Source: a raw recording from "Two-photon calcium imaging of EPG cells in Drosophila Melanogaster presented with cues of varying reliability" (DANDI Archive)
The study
The authors image EPG head-direction (compass) neurons in head-fixed Drosophila walking on an air-supported ball, with visual and/or wind cues, to ask how cue reliability shapes the head-direction signal and how cues are combined and learned.

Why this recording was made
It is one of many, not chosen for what it shows. A bright stripe rotates around an adult female (fly 66, 60D05/GCaMP7f) in open loop, independent of her turns; its speed, direction and position are not in the file. GCaMP7f brightens with calcium, a proxy for activity. The protocerebral bridge, a row of glomeruli, runs across the frame; each half maps the full circle of directions. Top: fluorescence. Bottom: rise above each pixel's 20th percentile in the clip, more smoothed; leftover brain movement also shows there. Each frame is the mean of 12 planes and two volumes, about 0.22 s apart, 0 to 29.88 s. Rigid in-plane motion correction; fixed contrast; view rotated 90 degrees and possibly mirrored; scale not recorded. Heading on the ball is given only as numbers each second to 27 s: nearly constant from about 3 to 8 s, with turns in both directions at other times.

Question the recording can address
Where along the bridge is EPG activity, does its position or strength change over time, and how does any change relate to the fly's turning?

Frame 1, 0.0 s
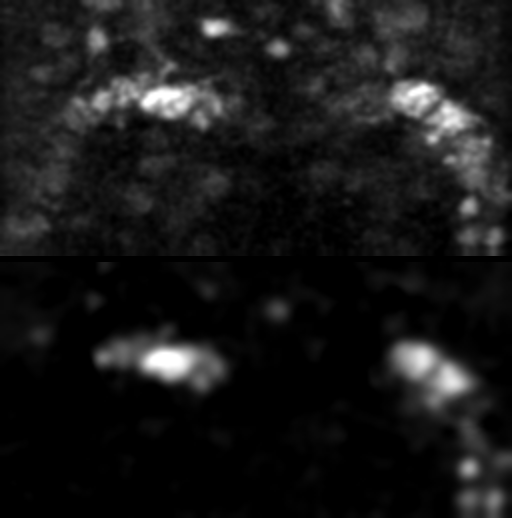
EPG neurons are the fly's compass cells. From other work, each has its dendrites in one wedge of the ring-shaped ellipsoid body and sends its axon to one glomerulus of the protocerebral bridge. Local excitation and broad inhibition, partly through Delta7 neurons in the bridge, let one group of neighbours stay active while the rest are suppressed. PEN neurons push this "bump" around the ring when the fly turns (PMC5440168), while ring neurons anchor it to visual cues. Because each half of the bridge maps the full circle, one heading estimate should appear as two matching peaks that travel together. Here the stripe rotates regardless of her turns, so visual and self-motion cues can disagree, and the bump's path may show which one it follows.

At this moment the compass holds one concentrated estimate. Calcium is high in two adjoining glomeruli in one half of the bridge (half A below), lying toward its outer end, and in a single patch with weaker flanks in the other half (half B). The glomeruli near the midline and much of the outer bridge are dim. This pairing fits one bump shared by both halves. The round spots beyond A's outer end are an artefact of the first scan rather than neurons: they appear at the same place in the first frame of another recording of this fly. One frame cannot show what is driving the bump.

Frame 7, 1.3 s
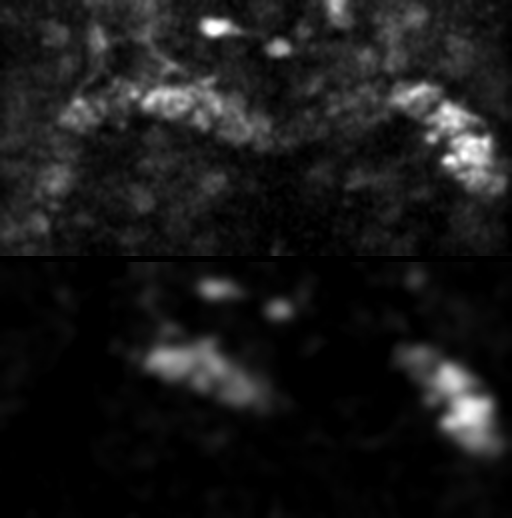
The compass estimate rotates by a little over one glomerulus, about 55 degrees. In half A, activity passes to the next glomerulus away from the midline as the trailing one fades; in half B, it spreads toward the midline as its original peak weakens. Both peaks therefore move the same way along the bridge, toward A's outer end, as expected for one bump turning around the ring; in other work the two bridge peaks likewise sweep in parallel, like windshield wipers (PMC5440168). Most of the handoff occurs between 0.7 and 1.1 s, then it nearly pauses. Neighbours overlap, so this looks like a slide rather than a jump, though slow GCaMP decay adds to the overlap.

The slide falls within the second in which the heading record drops by 81 degrees, so PEN input from this turn is a plausible driver. The moving stripe cannot be ruled out, because its position is unknown. The midline-ward peak is now dimmer and broader than its partner, perhaps because of unequal drive or plane sampling.

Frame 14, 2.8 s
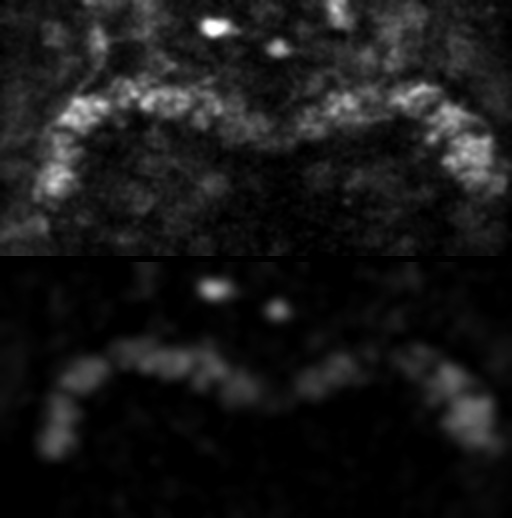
The single compass bump weakens in place and activity spreads to most of the bridge, so the circuit's heading estimate becomes much less selective. After holding to about 1.5 s, both peaks dim, mostly by 2.2 s, with little sliding. Nearly silent EPG glomeruli then brighten: faintly at B's outer end by 2.2 s, and near the midline of half A by 2.4 s. These positions fit the same headings mapped in both halves, so a matched set of EPG neurons, more than a quarter-circle from the bump, is being recruited. The old peak survives best in A's outer glomeruli. Average calcium along the bridge hardly falls, so activity is being redistributed rather than simply lost.

Because fading comes first, a likely explanation is that a weaker bump drives less Delta7-mediated inhibition, releasing its competitors. The fade starts in a second with almost no turning, which fits other work in which bump amplitude varies with angular velocity (PMC5440168). The spread overlaps a 55-degree turn in the opposite sense to the first one, so conflict between self-motion and the stripe, or the start of a jump, are alternatives.

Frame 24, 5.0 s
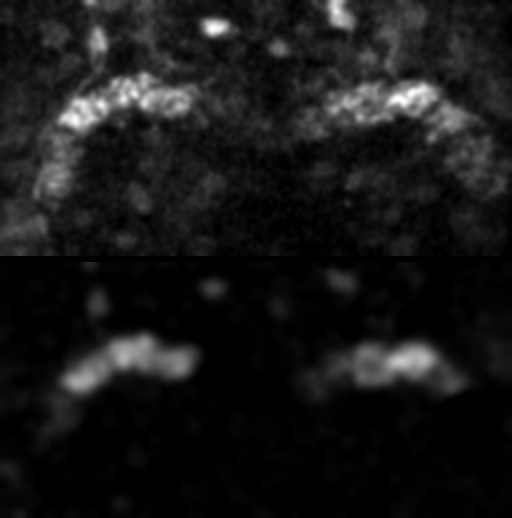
The compass settles on a weak bump, then abruptly re-forms it about a third of a circle away. By 3.3 s the diffuse activity has narrowed to the outer ends of the bridge and the glomeruli flanking the midline. Since each half maps the circle, these sites are probably one bump straddling the map's ends, the seam.

The bump holds there until 4.4 s. By 4.6 s several glomeruli in the middle of both halves brighten together while B's outer end still glows, and by 5.0 s they form two matched peaks, roughly half as strong as those at the start. The estimate moves by about 120 to 140 degrees in less than half a second, by the shorter route toward A's outer end. Old and new glomeruli glow together in one frame, so a jump in which inhibition suppresses the losing group and a very fast slide cannot be told apart.

Heading is nearly constant here, so turn-driven PEN input is an unlikely cause. The moving stripe acting through ring neurons, or the weak bump's own instability, could explain the shift; the regained strength may also reflect arousal or walking.

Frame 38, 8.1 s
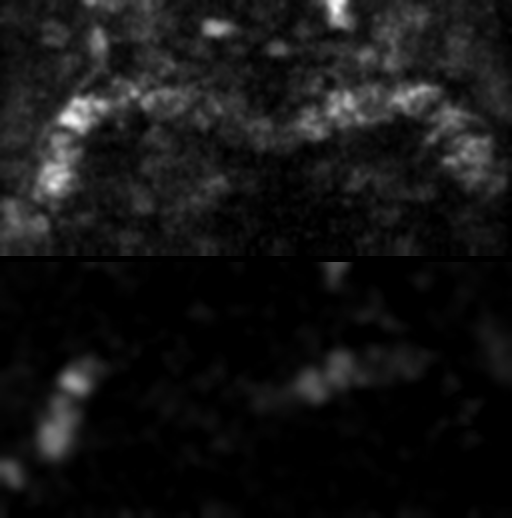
The compass bump reverses, sliding about one and a half glomeruli back toward the seam, and then weakens almost in place. Between 5.0 and 6.5 s B's outer glomeruli gain calcium while those nearer the midline fade; in half A, activity shifts toward the midline. Both peaks thus travel toward B's outer end, as one bump turning around the ring should, but opposite to the first slide. Unlike the abrupt shift before it, activity passes between neighbours, with overlap, at about 45 degrees per second. From 6.5 s the drift slows to roughly 10 degrees per second, and by 8.1 s the trailing glomeruli have dimmed further, leaving a narrower, weaker bump.

Heading stays nearly constant, so turn-driven PEN input is an unlikely source. The moving stripe, through ring neurons, could be pulling the bump, though spontaneous drift toward the seam position it occupied before 4.4 s is also possible. The weakness may reflect the lack of turning or low arousal; activity is low for the whole of this steady stretch.

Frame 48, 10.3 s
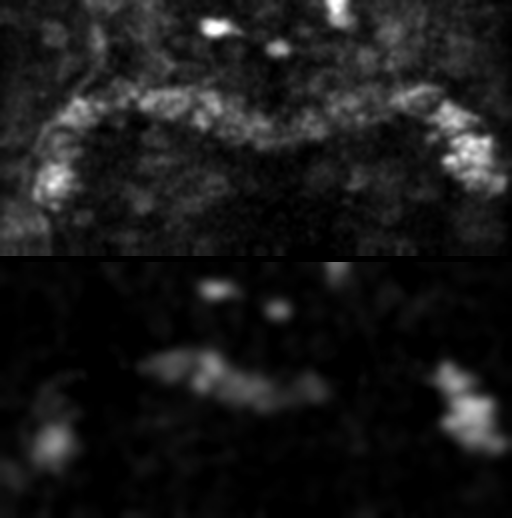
The compass bump regains strength and travels across the seam between the ends of the bridge map. Activity first spreads along part of the bridge, then by 9.2 s EPG calcium surges at A's outer end and rises near the midline of half B. It holds there until about 9.8 s, and by 10.3 s activity reaches B's inner and middle glomeruli and extends inward from A's outer end, while the old sites at the opposite ends dim. Each half thus loses activity at one edge and regains it at the other, as expected for one bump continuing around the ring. This supports the earlier seam reading, and the direction, toward B's outer end, matches the 5.0 to 6.5 s slide.

The record changes by only 6 degrees until 9 s, so the arrival at the seam comes before any clear turn; the stripe or drift may have brought it there. It then rises by 103 degrees between 9 and 10 s, as the bump strengthens and starts to leave the seam, so PEN input may now contribute. The renewed strength fits resumed movement.

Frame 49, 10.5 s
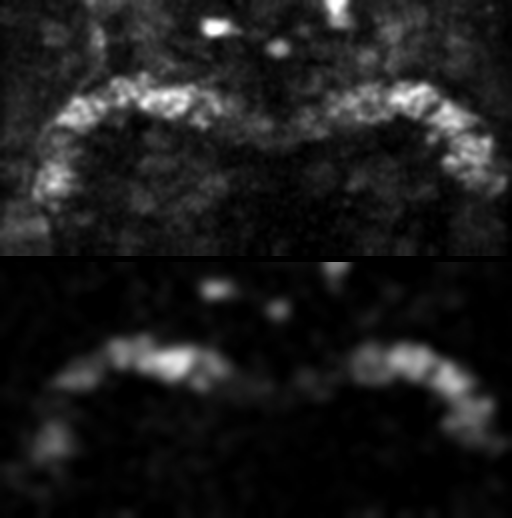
The compass bump leaves the seam and swings rapidly into the middle of the bridge map, carrying the heading estimate on in the direction it was already travelling. In half B, activity shifts outward as the glomeruli near the midline fade and middle ones reach high calcium; in half A, it shifts inward from the outer end to the middle. Both peaks move the same way by about two glomeruli, roughly 85 to 105 degrees, within about 0.2 s.

This is many times faster than the 5.0 to 6.5 s slide, so a stripe turning at constant speed would not by itself explain both. The record rose by 103 degrees in the second ending at 10 s, so a quick turn acting through PEN neurons is a good candidate, although one heading per second cannot time it against the swing. The bump may also have lagged and then caught up with the stripe. The broad activity and leftover glow at the outer ends probably include slow GCaMP decay and frame averaging, so a short jump remains possible.

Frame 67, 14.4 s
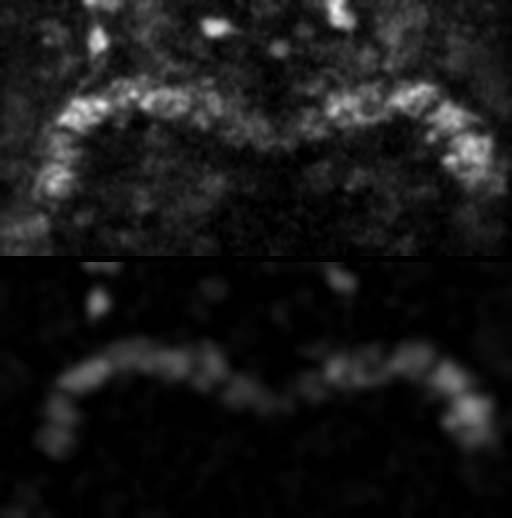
The compass first commits to one heading, then loses its selectivity. From 10.5 to 11.8 s the two matched peaks strengthen with little net travel, while leftover calcium at B's outer end disappears. This fits decay of the earlier signal plus local excitation and Delta7-mediated inhibition sharpening the winning bump. The record falls by 163 degrees between 10 and 12 s, yet the bump hardly moves, so here it does not follow her turn; the stripe or local attraction may be holding it.

The peaks then dim in place by 12.4 s, and by 13.1 s activity has spread along most of both halves, including that outer end. It stays weak and broad to 14.4 s, with faint maxima that may be two competing heading estimates rather than one bump. Average calcium falls by only about a third while the bump almost vanishes, so EPG activity is mainly redistributed.

As at 2.8 s, fading precedes or accompanies the spread, so weaker inhibition is plausible. The collapse begins as her turning stops: heading changes by only 6 degrees from 12 to 14 s. Loss of movement-related drive is therefore a good candidate, with stripe conflict an alternative.

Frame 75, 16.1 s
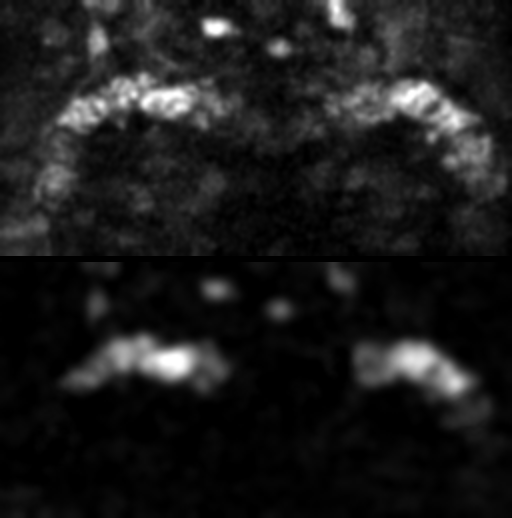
The compass settles on the seam heading again, then swings strongly into the middle of its map. By 14.6 s the diffuse activity has contracted to the outer ends and midline glomeruli, so the spread at 14.4 s was probably a handover between headings rather than lasting competition. That weak bump holds until 15.5 s. By 15.9 s middle glomeruli of both halves surge, and by 16.1 s the seam glomeruli have dimmed, consistent with renewed inhibition. Brief overlap links A's outer end to A's middle, and B's midline to B's middle, favouring a fast slide over a jump. The bump covers about 150 degrees in 0.65 s, toward B's outer end.

This swing matches the 10.3 to 10.5 s one in direction, and each goes with a rise of about 100 degrees in the heading record, from 9 to 10 s and from 15 to 16 s. That favours turn signals through PEN neurons, perhaps added to the stripe's pull. The shift ending at 5.0 s differs: it went the other way and without a turn. The bump thus reached similar positions about 5.5 s apart, but not by one steady rotation, so the interval alone does not reveal the stripe.

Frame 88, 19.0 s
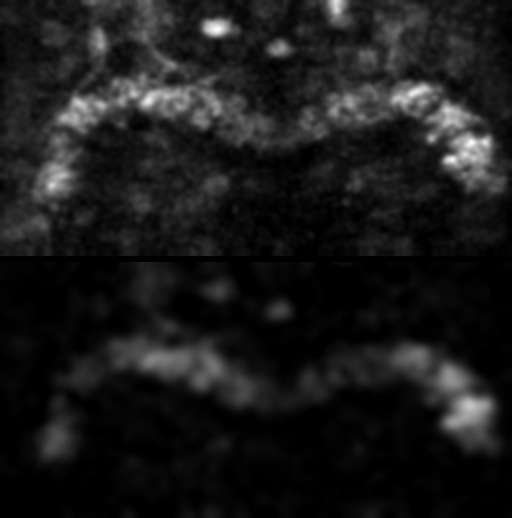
The compass holds one heading, edges back the way it came, then loses selectivity again. Both peaks stay strong in the middle of their halves until 17.4 s, as expected if local excitation and Delta7-mediated inhibition sustain the winning bump. By 18.1 s activity leans outward in half A and toward the midline in half B, a shift of about 45 degrees toward A's outer end. This reverses the swing into mid-map and matches the very first slide. It partly retreats in both halves by 18.5 s.

The reversal falls in a second when the heading record drops by 145 degrees, and the first slide went with a drop of 81 degrees. Turns in this sense thus tend to move the bump toward A's outer end, and turns in the other sense toward B's, as PEN input should, although the bump moves far less than she turns.

By 19.0 s the middle glomeruli have dimmed, while weak calcium appears near the midline and at B's previously quiet outer end; A's outer end stays brightest. This resembles the spread before the bump settled at the seam at 14.6 s, so another handover is probably starting. The fade again comes as turning slows, to 20 degrees in the last second, so lower movement-related drive is plausible.

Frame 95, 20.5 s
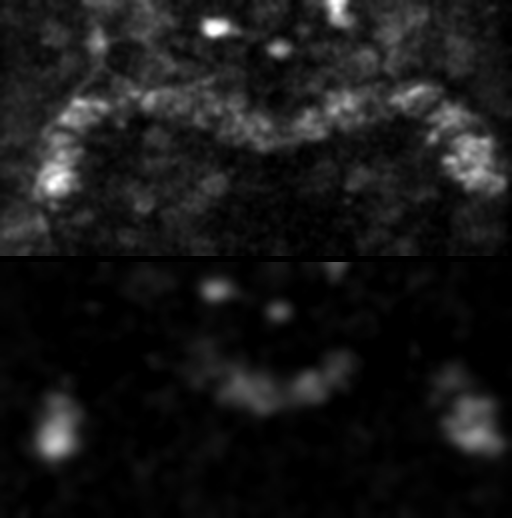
The compass estimate completes the handover to the seam, but with a brief backslide on the way. From 19.0 to 19.6 s the middle glomeruli of both halves lose calcium while activity concentrates at the outer ends and around the midline, continuing the travel toward A's outer end that began near 18 s. By 20.1 s B's middle glomeruli and matching glomeruli nearer A's outer end brighten again, then fall mostly quiet between 20.3 and 20.5 s. Because both halves regress together, by about 25 degrees, the bump or its trailing edge probably wavered between neighbouring headings. The heading record has now turned to rising, by 46 degrees from 19 to 20 s, and the backslide has the direction that went with rises at 10 and 16 s. A turn acting through PEN neurons is therefore a plausible cause; stripe conflict or weak inhibition could also contribute.

The net advance is clearer: B's outer end gains and becomes the brightest, while A's weakens slightly. The bump comes to the seam from the opposite side to its arrival near 9 s, so these visits are not turns of one steady rotation.

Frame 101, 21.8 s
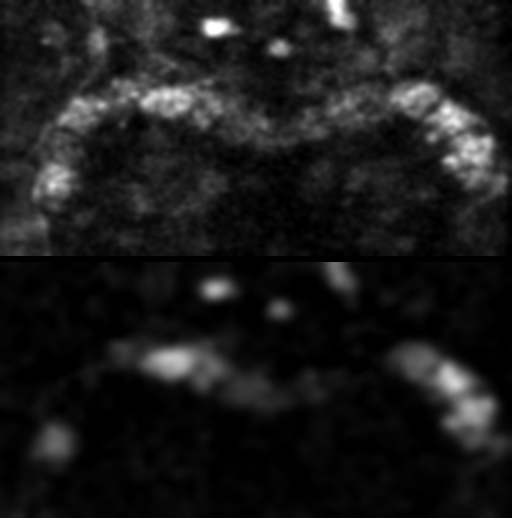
The compass bump leaves the seam and slides back toward the middle of its map, strengthening as it goes. The seam population holds until 20.9 s, although B's outer end begins to fade. From 21.2 s calcium spreads outward from the midline in that half, and by 21.6 to 21.8 s its middle glomeruli are the brightest while the midline dims. In half A, activity extends inward from the outer end over the same interval. Both peaks travel the same way, toward B's outer end, reversing the approach to the seam, and neighbours light up in sequence over about 0.6 s, so this exit is more clearly a slide than the abrupt shift before 5.0 s. The weak glow left at B's outer end is probably slow GCaMP decay or incomplete suppression.

The bump moves about 65 to 75 degrees within a two-second stretch in which the heading record rises by 203 degrees. The exits near 10 and 16 s also went with rises and had the same direction, which strengthens the case that turns, through PEN neurons, move the bump. It covers only about a third of her turn, so the stripe or other anchoring may be opposing it. The growing peaks fit movement-related drive amplified by local excitation, though stronger visual drive at these headings is possible.

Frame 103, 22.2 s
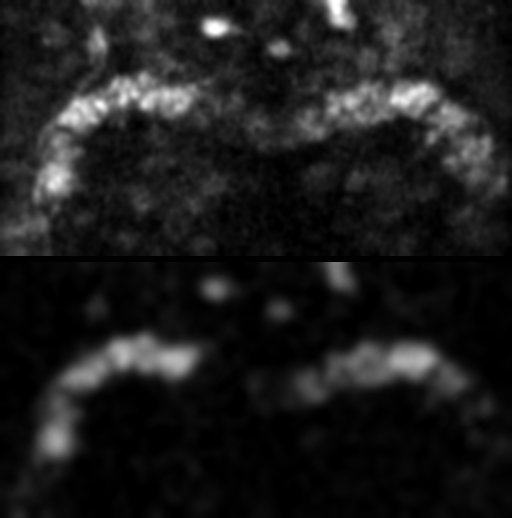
The compass bump keeps moving toward B's outer end but becomes broader, so the heading estimate advances with less selectivity. At 22.0 s the two peaks dim while weak calcium spreads along almost the whole bridge, and by 22.2 s the midline is largely suppressed again. In half B, activity now runs from the middle glomeruli to the outer end; in half A, the outer glomeruli fade as the middle ones take over, with a weaker tail toward the midline. Both halves therefore shift the same way, by at least two glomeruli in 0.4 s, and the outer-end and near-midline tails probably represent matching headings.

The rebrightening outer end means the glow there at 21.8 s was not simply GCaMP decay, as I suggested; new drive or released inhibition is likelier. Unlike earlier passes, the bump does not sharpen and dwell at mid-map. The heading record rises by 136 degrees up to 22 s, so a turn acting through PEN neurons is a good candidate for this advance, and the stripe may be adding or conflicting.

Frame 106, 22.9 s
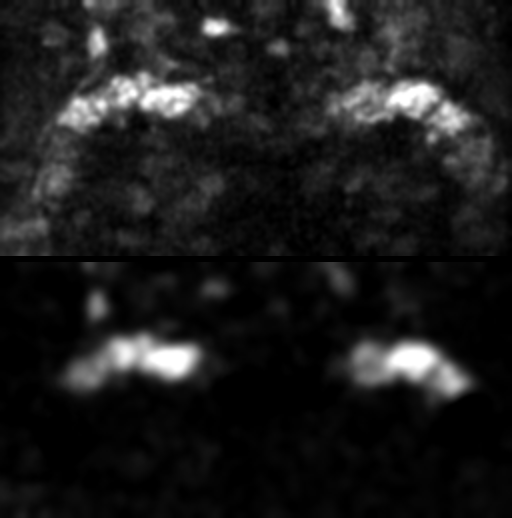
The compass drops its broad, partly advanced estimate and sharpens to one strong bump at mid-map. Little changes until 22.5 s; then B's outer-end glomeruli and A's near-midline glomeruli, which represent matching headings at the bump's leading edge, lose calcium together and are nearly quiet by 22.7 s. Middle glomeruli in both halves brighten meanwhile, the pattern expected if local excitation strengthens the winning group and Delta7-mediated inhibition silences its rivals.

This is also a backslide of roughly one glomerulus: activity leans toward the midline in half B and outward in half A, opposite to the travel of the last second, although the brightest glomeruli barely move. About a third of the latest advance is given back, so part of it was a transient spread. This pass does sharpen at mid-map, only later than I judged.

The heading record reverses just here, falling by 168 degrees between 22 and 23 s after its steep rise. The bump's reversal has the sense that went with falls in the first second and at 17 to 18 s, so a turn acting through PEN neurons is the likeliest cause. The stripe may also drive these headings well and help sharpen the bump.

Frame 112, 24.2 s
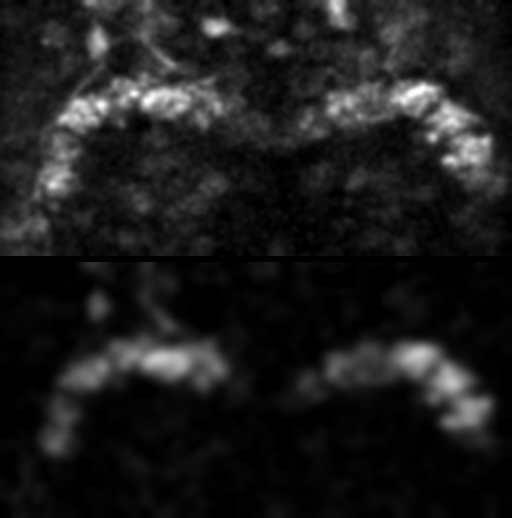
The compass bump first slides further back, then loses selectivity. From 22.9 to 23.6 s, calcium in half B falls toward the outer side and rises nearer the midline, while in half A the midline-side glomeruli fade and the next outer ones light up in turn. Both peaks thus move nearly one glomerulus toward A's outer end and stay strong, so the backslide at 22.9 s was real rather than just a trimmed edge. A stripe turning steadily one way would not explain this alone. The heading record falls by 319 degrees from 22 to 24 s, the sense in which turns have moved the bump this way before, so PEN input is the better candidate, though the bump moves only about a quarter as far as she turns.

From 24.0 s the peaks dim while calcium returns at B's outer end and A's midline side, matching headings well away from the peak, so weaker inhibition may be starting another handover. This time she has been turning fast, so a pause in movement does not explain the fade; conflict with the stripe could. A thin neurite that joins half B near its mid-map glomeruli is bright while the bump sits there, so it probably belongs to an active EPG neuron rather than revealing brain movement.

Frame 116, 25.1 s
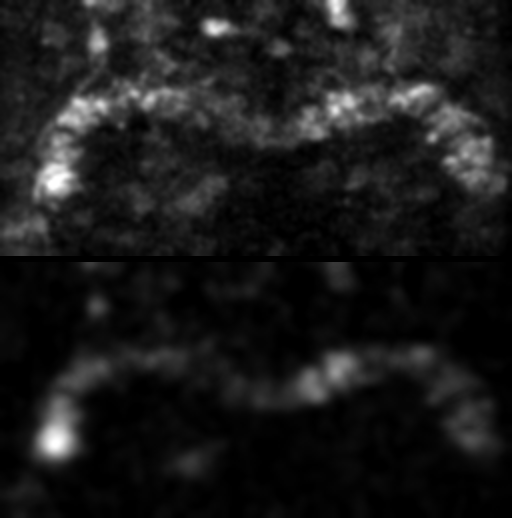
The compass hands its estimate from the mid-map position to the neighbourhood of the seam, after the old bump briefly recovers. At 24.4 s both old peaks strengthen while B's outer end dims, so the fade I took for the start of a handover was premature. From 24.6 s that outer end and the glomeruli near the midline of half A gain calcium together. Activity is nearly even along both halves at 24.9 s, and by 25.1 s the new sites dominate as the old peaks collapse.

The glomeruli between old and new sites never become the peak, so this looks more like competition, with the winner suppressing the loser through Delta7-mediated inhibition, than a slide; a fast slide blurred by GCaMP decay remains possible. The new site lies close to half a circle from the old one, so the direction of travel cannot be read, and the continuing fall in heading, 85 degrees between 24 and 25 s, cannot be tested against it.

The bump lands about one glomerulus beside its seam position at 20.5 s, so it has not simply returned to the same heading. Re-anchoring by the stripe through ring neurons, or instability of a weakened bump, could explain the switch.

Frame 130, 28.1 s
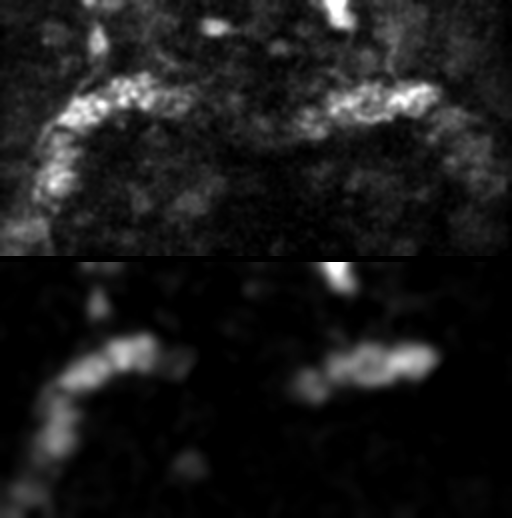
The compass first settles beside the seam, makes a false start, then swings toward mid-map. By 25.5 s the rival glomeruli left active at 25.1 s have gone nearly quiet, as expected if Delta7-mediated inhibition completes the handover. The bump holds to 26.2 s. At 26.6 s activity reaches inward from B's outer end and outward from near A's midline, an advance of 30 to 40 degrees toward A's outer end, but both peaks retreat by 27.0 to 27.3 s. Only between 27.7 and 28.1 s do middle glomeruli surge in both halves, while the older sites dim but stay active, carrying the bump roughly 70 degrees in the same direction as the false start.

This matched advance and retreat probably reflects one bump wavering between headings, perhaps because stripe and self-motion cues disagree. Heading is nearly steady from 25 to 26 s, while the bump holds, and falls by 68 degrees from 26 to 27 s; the false start has the direction that usually goes with falls, but the retreat does not.

This exit runs opposite to those near 10, 16 and 21 s, as a steadily rotating stripe alone would not predict. The heading record ends at 27 s, so a turn contributing to the last swing cannot be tested.

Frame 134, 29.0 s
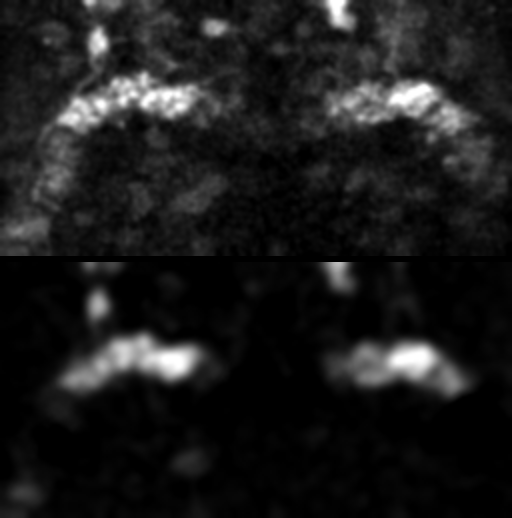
The compass bump finishes leaving the seam and keeps sliding toward A's outer end, gaining strength and shedding its trailing edge. In half B, the outer-end glomeruli dim steadily until nearly quiet, while the glomerulus nearest the midline among those active brightens in every frame and becomes the peak by 29.0 s. In half A, near-midline activity fades by 28.8 s, the outer-middle glomerulus comes to dominate, and its next outer neighbour lights up at 29.0 s. The false start is not repeated.

Neighbours trade activity gradually, favouring a slide over a jump; local excitation probably recruits the leading EPG neurons as Delta7-mediated inhibition and GCaMP decay clear the trailing ones. The shift is a little over one glomerulus in 0.9 s, about 60 to 70 degrees per second. The direction is the one that went with falling heading earlier, so a turn acting through PEN neurons is plausible, but without headings the stripe cannot be excluded.

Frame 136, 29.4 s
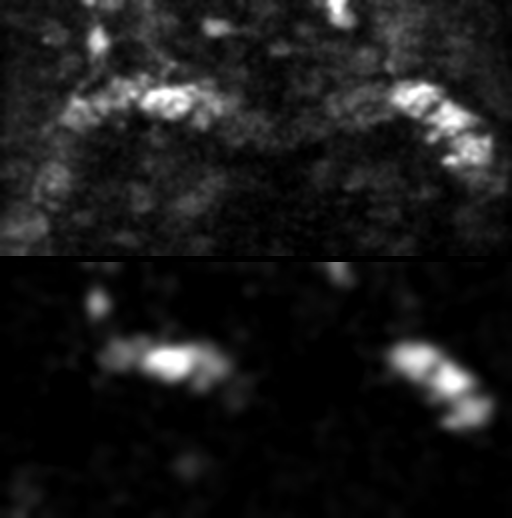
The compass bump keeps sliding toward A's outer end, now faster and narrower. In half A, calcium rises in sequence across the next two outer glomeruli; the first becomes the peak by 29.4 s while the glomeruli behind it go nearly quiet. In half B, the brightest glomerulus keeps its lead, but its outer neighbours fade and the next one toward the midline brightens. This stepwise recruitment and matched trimming fit a slide in which leading EPG neurons are excited and trailing ones suppressed, probably through Delta7 neurons.

The halves need not switch peaks together: in other work, EPG neurons of the two halves interleave around the ring, offset by about half a glomerulus.

The estimate moves about 55 to 70 degrees in 0.4 s, perhaps 130 to 160 degrees per second, roughly twice the pace up to 29.0 s. A stripe moving at constant speed would not by itself produce this acceleration. Catching up with the stripe or a turn acting through PEN neurons could, and neither can be tested without headings or stripe position.

